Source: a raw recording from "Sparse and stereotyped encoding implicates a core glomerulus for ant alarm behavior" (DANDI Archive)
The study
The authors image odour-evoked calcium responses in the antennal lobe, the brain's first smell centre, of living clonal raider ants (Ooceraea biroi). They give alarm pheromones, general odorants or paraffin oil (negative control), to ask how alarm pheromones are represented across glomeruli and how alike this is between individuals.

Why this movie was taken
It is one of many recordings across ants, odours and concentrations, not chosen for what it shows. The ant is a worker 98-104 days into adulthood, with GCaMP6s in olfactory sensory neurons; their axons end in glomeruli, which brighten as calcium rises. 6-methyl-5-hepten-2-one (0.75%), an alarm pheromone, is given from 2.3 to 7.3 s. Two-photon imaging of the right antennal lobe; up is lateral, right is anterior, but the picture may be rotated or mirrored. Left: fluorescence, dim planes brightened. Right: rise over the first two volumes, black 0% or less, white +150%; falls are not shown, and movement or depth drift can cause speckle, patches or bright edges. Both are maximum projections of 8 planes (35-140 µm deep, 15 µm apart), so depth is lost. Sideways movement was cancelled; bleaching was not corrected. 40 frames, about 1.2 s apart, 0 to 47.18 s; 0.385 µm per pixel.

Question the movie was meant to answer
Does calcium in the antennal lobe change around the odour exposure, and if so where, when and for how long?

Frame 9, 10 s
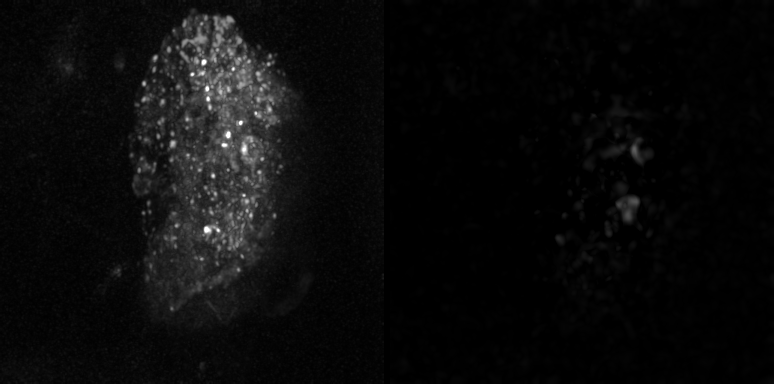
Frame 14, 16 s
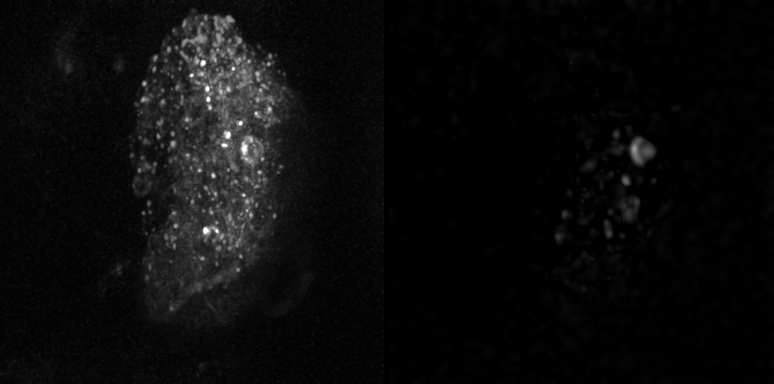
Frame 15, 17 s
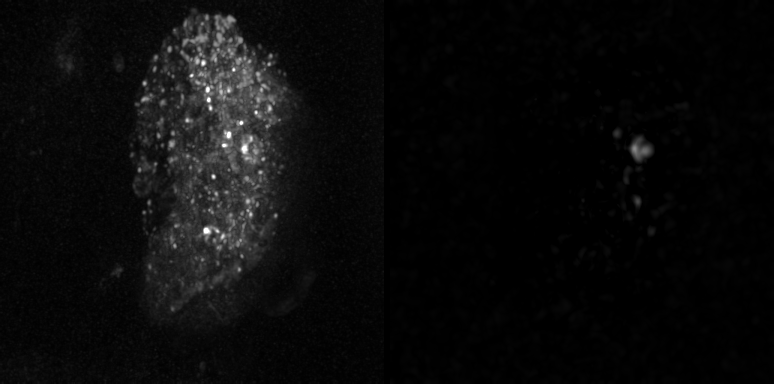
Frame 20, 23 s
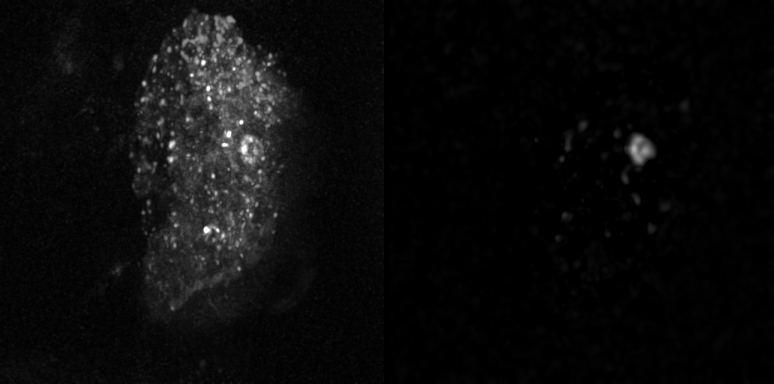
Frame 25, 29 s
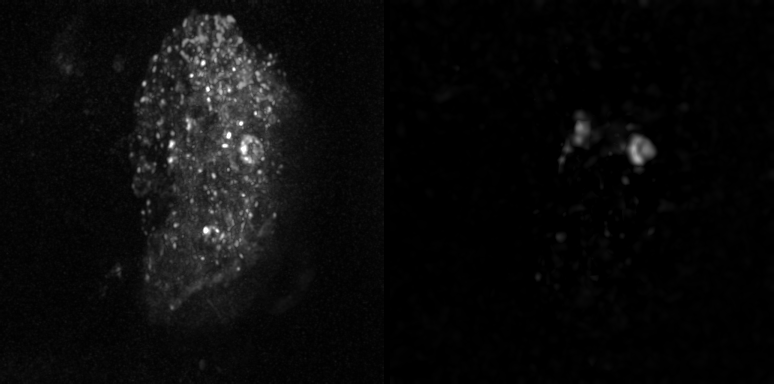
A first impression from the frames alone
The calcium rise spreads across one glomerulus, from posterior crescent to patch to closed ring. Seen: the posterior rim leads at 8-10 s and the anterior part fills in by 12-16 s. The signal is an arc with a core at about 17-33 s and a clear ring around a dim centre by 38-40 s. Established: axons sharing a receptor normally converge on one glomerulus and are expected to be driven together. Inference: subsets of axons may be recruited in turn, for example from different antennal positions or with different thresholds. Local presynaptic inhibition or spreading modulation could also act unevenly inside the glomerulus. Slow depth drift through a hollow shell is the main alternative.

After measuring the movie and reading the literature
Smell-centre unit brightens at one edge first
In 2 of 3 recordings of one ant smelling an alarm pheromone, and in neither of two other ants, one side of a tiny ball of nerve endings appeared to brighten about two seconds before the other, but flattening the depth planes into one picture could have produced this, and the later change to a ring is probably mostly a focus shift.

The test that would settle this, time courses in single planes, cannot be run on projected movies, and the same-dose repeat came out against a fixed order. That limits everything below.

Odour-sensing axons sharing a receptor meet in one glomerulus and are usually averaged as one unit. The first reader saw calcium rise there as a posterior crescent, then a patch, then a ring. The pictures are as described, but hold two different events.

First event: seen. Half-plateau times ran from 10.8 s at the posterior rim to 13.0 s at the anterior, and the posterior lead over frames 8-14 stayed positive for 121 of 121 choices of centre, with varying size. The same ant at 12% gave the same (121 of 121) and a similar map (r 0.71). Its second 0.75% recording gave no reliable lead (68 of 121), and two other ants did not confirm it: reversed in one, spoiled by a jump in the other. The count is 2 of 3 recordings of one ant, and 1 of 3 ants.

Could projection make this? Yes. The structure is 10.7 um wide, the planes are 15 um apart, and falls are clipped. In a simulation, two synchronous halves gave a false lead of 0.18 when one lost a hidden 15%; the measured lead was 0.18. No fall was visible beforehand, though a maximum projection can hide one. Crescent and patch may also be profiles at different depths, even two glomeruli. Staggered axon groups are possible but untested; I give them 15%.

Second event: the patch-to-ring change occurs in 0 of 5 other movies. Core and rim trade brightness abruptly. At frame 15 the rim fell from 56 to 41 while the core rose, and texture outside stepped at that frame, the largest step of the recording. Core/rim followed outside texture (r -0.84; detrended -0.57, p 0.026). GCaMP6s should not drop and recover so fast (established), so a small focus change across an uneven glomerulus is the best account (inference, 75%). Against it, a second rim drop at frame 21 has no matching lobe-wide step, and the relation was absent in the same ant's other recordings (0.01, 0.20).

One spatial pattern carries 91% of the signal, as one unit would give.

The source paper was not found in the open literature, so whether it shows this is unknown; the group's follow-up averages each glomerulus over three planes. In Xenopus, single glomeruli already hold two axon groups of different sensitivity. Only a time order in an ant glomerulus would be left as new, and the data do not establish it.

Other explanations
A. Axon subsets of one glomerulus recruited in turn, posterior first: about 15%. For: same direction and similar map in 2 of 3 recordings of one ant, at two doses, in both panels. Against: no reliable lead in the same-dose repeat, none confirmed in 2 other ants (glomerulus matched across ants by position only), and simulated projection effects of the same size. Different antennal positions or thresholds: untested.
B. Axial drift as cause of the early lead too (part of the 60%). For: simulation. Against: the same order in two recordings; at 12% core/rim stays near 1.2 while outside PC1 drifts.
C. An earlier neighbour bleeding into the posterior rim: about 10%. A streak just behind is bright by frame 7 (28) and gone by frame 15. Against: at 12% it is weak (at most 17) while the lead is strong.
D. Baseline brightness or display bias: early/plateau correlates with baseline in the main movie (r 0.53 and 0.45), hardly at 12% (0.23 and 0.11). Masking by a brighter plane affects the left panel only in simulation, so cannot alone explain the rise panel.
E. Scan order: planes 15 um apart are about 0.1 s apart (inference), too short.
F. Presynaptic inhibition or spreading modulation: untested; no evidence either way.
C, D and F together with anything unforeseen make up what A and the projection reading leave.

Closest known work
Nearest opened: PMC8270923, Xenopus larvae, fast 4D calcium imaging of receptor-neuron terminals: single glomeruli typically contain two spatially separable axon groups with different sensitivity. Same: presynaptic, uneven inside one glomerulus. Differs: correlation mapping over a concentration series with drift correction; dynamic range, not a time order; not an insect. Left as new, if real: a posterior-before-anterior order of about 2 s in one glomerulus of one ant.
PMC11265976 (opened): same species, indicator and method; glomeruli averaged whole.
PMC6265328 (abstract only): mouse glomeruli with microdomains of different odour responses, rare in OMP+/-, frequent in OMP-/- mice.
PMC6397951 (abstract only): mouse juxtaglomerular cells, narrowly confined onset latencies per glomerulus.
PMC8460249 (abstract only): cockroach local interneurons, calcium across glomeruli.

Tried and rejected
A phase-correlation script failed on a library option and was rerun. Sideways jitter as cause of the rim/core change: residuals small and nearly uncorrelated with it. Core/rim against outside PC1 elsewhere: detrended r -0.65 in one other ant with jumps, 0.06 in the other, 0.01 and 0.20 in the same ant. NMF parts were not read as physiology because the ring part jumps between frames. Single early/plateau maps of the same-dose repeat first looked posterior-led (0.52 against 0.39; map match to the main movie r 0.41 in the rise panel, 0.14 in the left), but the centring test removed this. Rotated maps are descriptive: for smooth gradients they match little more than one direction. The axis was chosen after seeing the movie. The simulation uses chosen, not measured, plane brightness and fall sizes.

